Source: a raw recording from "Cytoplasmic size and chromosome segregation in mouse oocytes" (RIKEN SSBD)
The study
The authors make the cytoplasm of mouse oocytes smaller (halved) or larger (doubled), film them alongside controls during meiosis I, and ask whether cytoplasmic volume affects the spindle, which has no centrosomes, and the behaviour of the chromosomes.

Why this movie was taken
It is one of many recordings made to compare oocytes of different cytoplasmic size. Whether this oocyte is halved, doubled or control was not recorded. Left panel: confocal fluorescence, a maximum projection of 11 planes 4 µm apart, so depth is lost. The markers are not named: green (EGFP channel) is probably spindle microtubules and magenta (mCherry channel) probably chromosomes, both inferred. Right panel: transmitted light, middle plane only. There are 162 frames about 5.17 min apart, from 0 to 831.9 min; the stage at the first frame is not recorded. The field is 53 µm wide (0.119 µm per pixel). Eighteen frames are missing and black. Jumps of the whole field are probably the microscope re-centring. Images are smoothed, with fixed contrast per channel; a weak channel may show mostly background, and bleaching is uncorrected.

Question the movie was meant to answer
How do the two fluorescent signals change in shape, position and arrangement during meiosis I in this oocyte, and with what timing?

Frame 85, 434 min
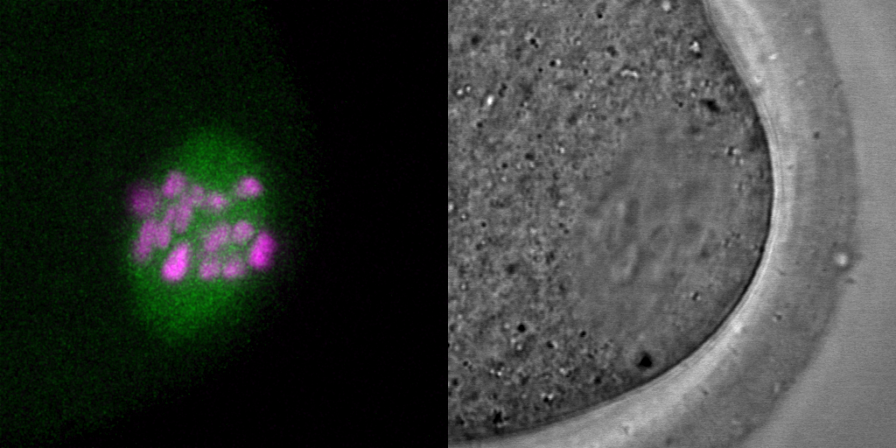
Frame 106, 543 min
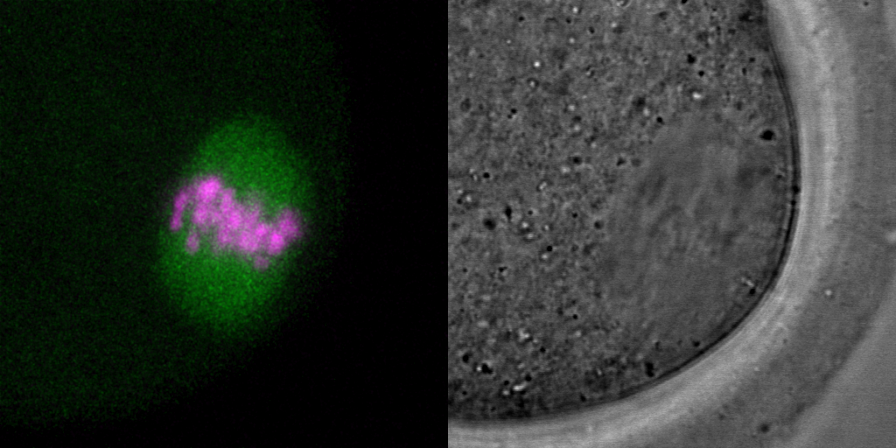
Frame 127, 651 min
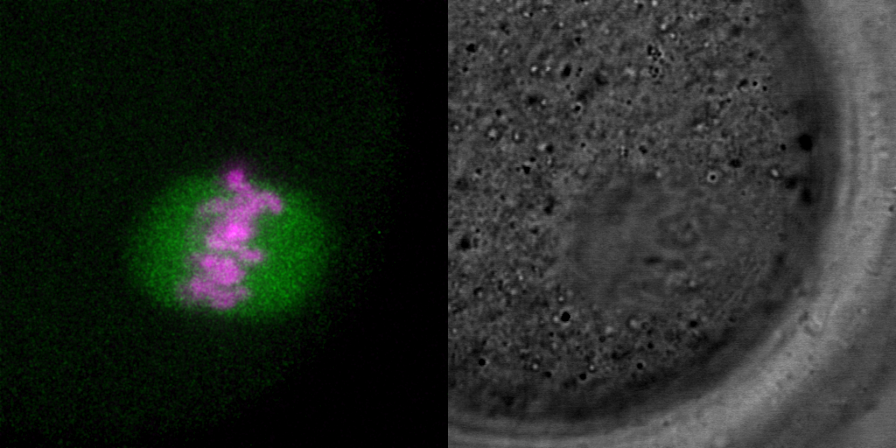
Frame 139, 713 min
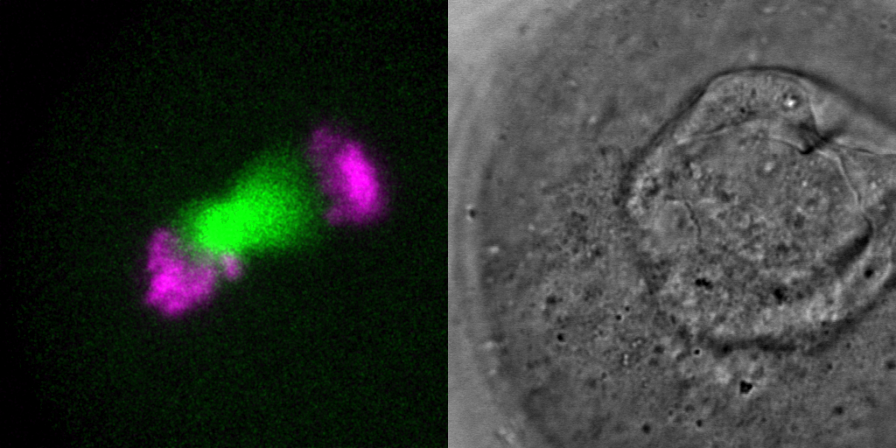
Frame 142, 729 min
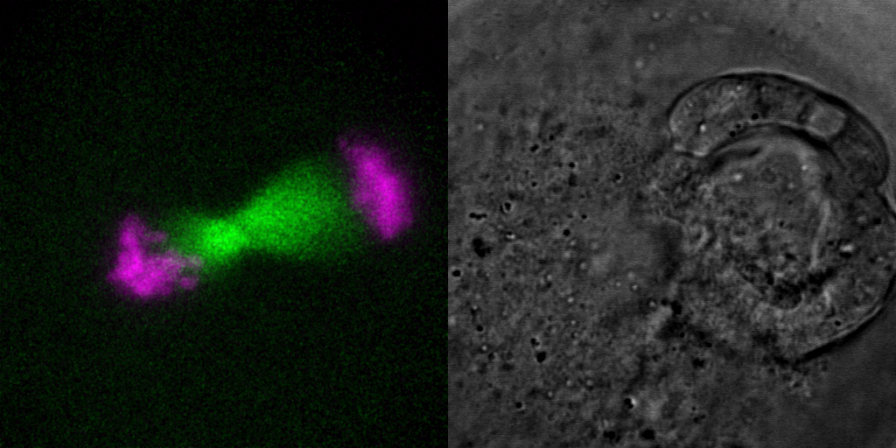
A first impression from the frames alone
Spindle lies parallel to the cortex for hours, turns by about 100 degrees, and anaphase follows within about 20 min. Seen: the spindle stays roughly parallel to the nearest cortex from about 372 to 543 min, turns between 548 and 640 min while its projection rounds up, and two chromosome sets are apart by 661 min. Established: mouse meiosis I spindles usually approach the cortex with one pole leading, so a long parallel stay is not the textbook route. Inference: this may be a late pivot in which one pole leaves or gains a cortical anchor, and its close timing to anaphase raises the possibility that turning and anaphase share a trigger or a readiness step. One event cannot separate coupling from coincidence, and a cell roll through depth remains possible.

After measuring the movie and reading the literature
Egg spindle pivots off the cortex before dividing
In one of five mouse egg cells examined, the chromosome-separating spindle lay flat along the cell edge for almost three hours and then swung by about 100 degrees as seen in projection, at first while the rest of the cell stayed still; chromosomes separated soon after, but similar swings at other times argue against a link with division.

The meiosis I spindle of the mouse oocyte usually nears the cortex with one pole leading and starts anaphase roughly perpendicular to it (PMC6168559). In this one oocyte it did something else first. From 372 to 543 min it lay at 7 ± 5 degrees to the local cortex, 11-13 µm beneath it. It then turned about 104 degrees in projection by 636 min, the chromosome plate turning with it. Its angle to the cortex rose to 77 degrees, peaked at 87, and fell back to 56. Chromosome sets were apart by 661 min.

What could not be tested comes first. There is no z-stack, so the true angle is unknown, and after about 600 min the cytoplasm cannot be followed. Part of the second half may be a roll of the cell through depth. The cause is untested.

For the first half the spindle, not the cell, turns in the image plane. The cortex tangent stays put, and over 11 of 11 usable frame pairs the cytoplasm rotates by a net 0 degrees against +47 for the spindle, correlating as well as during the still plateau. The same test detects real rotation in movie L25. A model in which the spindle stays tangent to a rolling spherical cell misses the observed lengths or distances in 11 of 11 frames, though narrowly at frame 125. The maximum projection therefore cannot easily create the turn, but it distorts its size.

A link to anaphase is not supported. The same spindle turned about 130 degrees at 258-398 min at similar speed, mostly staying parallel to the cortex, and anaphase waited 250 min. In L25 the main turn, largely rotation of the cell, ended about 100 min before anaphase. Three of four further oocytes change angle or tilt within about 50 min of anaphase. One of these was already end-on two hours earlier and another had only just become bipolar. The exact sequence repeats in none of the three other movies.

Nearest in print is PMC6168559, which describes non-perpendicular cortical meiosis I spindles and cites disagreement about a parallel spindle rotating after anaphase. In meiosis II, rotation follows anaphase and depends on the furrow. What remains new is modest: one timed example in which most of the turn comes before anaphase and any visible furrow. The source paper's full text was not available, and its abstract does not mention this.

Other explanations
1. In-plane rotation of the whole cell: about 3% for the first half. Against: fixed tangent, zero net cytoplasm rotation in 11 pairs, positive control. Not testable in the second half.
2. Roll of the cell through depth: about 25% as main cause of the second half, 50% as contributor. For: cytoplasm decorrelates, cortex defocuses, spindle-cortex distance rises from 11 to 15-16 µm, spindle foreshortens, and the oocyte and polar body appear to roll at 660-740 min. Against: tangent-roll model misses in 11 of 11 frames, narrowly at f125.
3. Turn and anaphase close by chance, in late metaphase: about 75%. For: earlier 130 deg turn without anaphase; L25 turn ended about 100 min before anaphase.
4. Shared trigger: about 8%. For: both L24 oocytes change angle or tilt within about 50 min of anaphase. Against: one was already end-on about two hours earlier, plus rival 3.
5. Fitting or projection error: about 2% for existence of a turn (spindle and plate axes agree), but projection certainly distorts its size.

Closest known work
Nearest: PMC6168559 (opened, passages), mouse meiosis I live. It notes conflicting reports that the MI spindle lies parallel and rotates 90 deg following anaphase; finds most oocytes start anaphase perpendicular, with a non-perpendicular class (n = 14 in the distance comparison; midzone-cortex 7.1 against 23.8 µm). Same: cortical non-perpendicular MI spindles and a near-perpendicular outcome. Left as new: a timed hours-long parallel stay with most of the turn before anaphase, in one oocyte.
PMC8448345 (opened): meiosis II rotation after anaphase, from furrow ingression and Ran/Cdc42 cortical attraction. Different division and timing.
PMC3179692 (opened): meiosis II rotation with cap protrusion and one-sided furrow. Different division and timing.
PMC7341875 (opened, passages): spindle speed and size around anaphase I; no pre-anaphase rotation in passages returned.
PMC3587830: not available.

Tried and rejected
- Patch tracking of granules: few reliable matches; replaced by whole-region correlation.
- The earlier summary of five selected pairs (-1.5 against +50 deg) is replaced by all 11 pairs (0 against +47).
- Whole-region correlation at f117-127 and f131-144 and before f79: at or near chance, so not measurable, not zero. It even misses the obvious turn after anaphase, a failed positive control for roll through depth.
- In L25 the cytoplasm accounts for only part of the spindle turn (19.5 of 27 and 19.5 of 39 deg), so some spindle pivot there is not excluded; its late frames 72-88 are not measurable. The spindle-cortex angle in L25 also varied (1-47 deg).
- Cortex tangents in L24 contaminated by neighbours and raw ellipse series swapping oocytes near f76: not used; per-oocyte fits instead.
- L32: spindle bipolar only about 30 min before anaphase, so it cannot test the delay.

